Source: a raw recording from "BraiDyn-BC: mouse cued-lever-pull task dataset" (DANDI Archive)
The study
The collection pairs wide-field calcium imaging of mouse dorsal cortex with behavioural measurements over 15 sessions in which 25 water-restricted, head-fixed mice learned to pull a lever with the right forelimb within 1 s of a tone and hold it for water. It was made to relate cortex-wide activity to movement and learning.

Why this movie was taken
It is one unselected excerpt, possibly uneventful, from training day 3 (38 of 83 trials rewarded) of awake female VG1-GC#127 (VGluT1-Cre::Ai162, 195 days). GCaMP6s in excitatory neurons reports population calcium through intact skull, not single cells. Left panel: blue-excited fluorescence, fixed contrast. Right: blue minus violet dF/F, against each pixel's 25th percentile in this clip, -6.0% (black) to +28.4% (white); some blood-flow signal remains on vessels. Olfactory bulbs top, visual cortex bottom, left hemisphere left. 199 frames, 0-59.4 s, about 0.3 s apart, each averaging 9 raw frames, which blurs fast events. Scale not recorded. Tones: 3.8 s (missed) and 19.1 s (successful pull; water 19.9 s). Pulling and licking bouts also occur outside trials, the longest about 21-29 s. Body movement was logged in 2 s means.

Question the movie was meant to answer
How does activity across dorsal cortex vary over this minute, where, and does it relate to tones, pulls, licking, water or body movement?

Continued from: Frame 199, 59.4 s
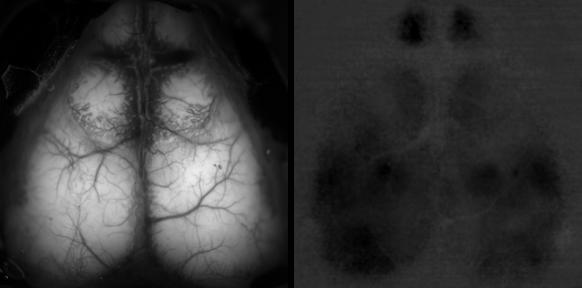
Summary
VGluT1 excitatory populations, linked across areas and hemispheres, alternate between shared surges and silences. GCaMP6s pools their firing with slow decay, and below reference means only the lower quarter of each point's range. From 5.7 s, all eleven sizeable logged pulling or licking bouts bring a surge, usually starting within about 0.3 s of the first contact. Frontal motor and lateral cortex, probably face and whisker areas, rise with or slightly before paired medial somatosensory foci, probably hindlimb and trunk, which usually outlast them. The foci persist until the bout ends and typically fade 0.5-0.9 s later. This fits motor drive at action onset, then bodily feedback while the lever is held. The right focus is clearly stronger in some bouts (10.5-12.0, 15.3 s), not all.

During the longest bout the foci stay active to about 28 s, before visual cortex rises in the stillness near 30 s. Shared silences recur between bouts, near 9.9, 13.2, 34.8, 38.7, 55.2 and 59.4 s. Sinus flares mark most bout onsets, probably as venous pressure or volume changes; they do not explain the surges, since the 45.6 s surge has almost none.

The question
The movie shows where and when activity varies, and links much of it to pulling and licking. Frontal and medial somatosensory signals follow the pull log beyond chance, the foci best about 0.6 s later; the same holds for the foci in two other sessions of this mouse. The foci outlast licking but not pulling at 46.5, 51 and 58 s, favouring limb or posture over the tongue.

The link is incomplete. Lateral cortex is strongly active at 17.1-19.5 s with no pull or lick logged, frontal cortex flashes at 38.1 s, and the contact at 38.9 s brings almost no surge. No tone response is clear: the patches near 3.8 s arise largely before the tone, and nothing steps up at 19.1 s. After the rewarded pull, frontal cortex falls and visual cortex climbs to 27%, but one rewarded trial cannot separate reward, arousal and vision.

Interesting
First, the medial somatosensory foci track how long the mouse pulls (about r = 0.8 over ten bouts, against 0.3 for frontal cortex), then become local low points (58.2 to 59.4 s; also low at 40.2 s). Lost thalamic drive or local inhibition could cause the reversal. The timing is fairly sure, the body part is not; limb and trunk video would test it.

Second, two surges (35.7, 52.8 s) begin with a very brief burst, about 25% in left frontal cortex and nearly absent from the violet reference, that halves within 0.6 s or less; a weaker flash at 38.1 s precedes contact by 0.8 s. It could be a motor command or an arousal burst. Confidence is moderate; faster imaging with muscle recording would test it.

Third, the olfactory bulbs tend to be low as pulling starts and rise about 1.2 s later (42.6-43.8, 46.5, 54.0 s). A rise at a similar lag, 0.9-1.2 s, recurs in two other sessions of this mouse. Changed sniffing after movement could explain it. The rise is moderately sure, its cause is not, and the last bout fits poorly. Recording respiration, with brief naris occlusion, would test it.

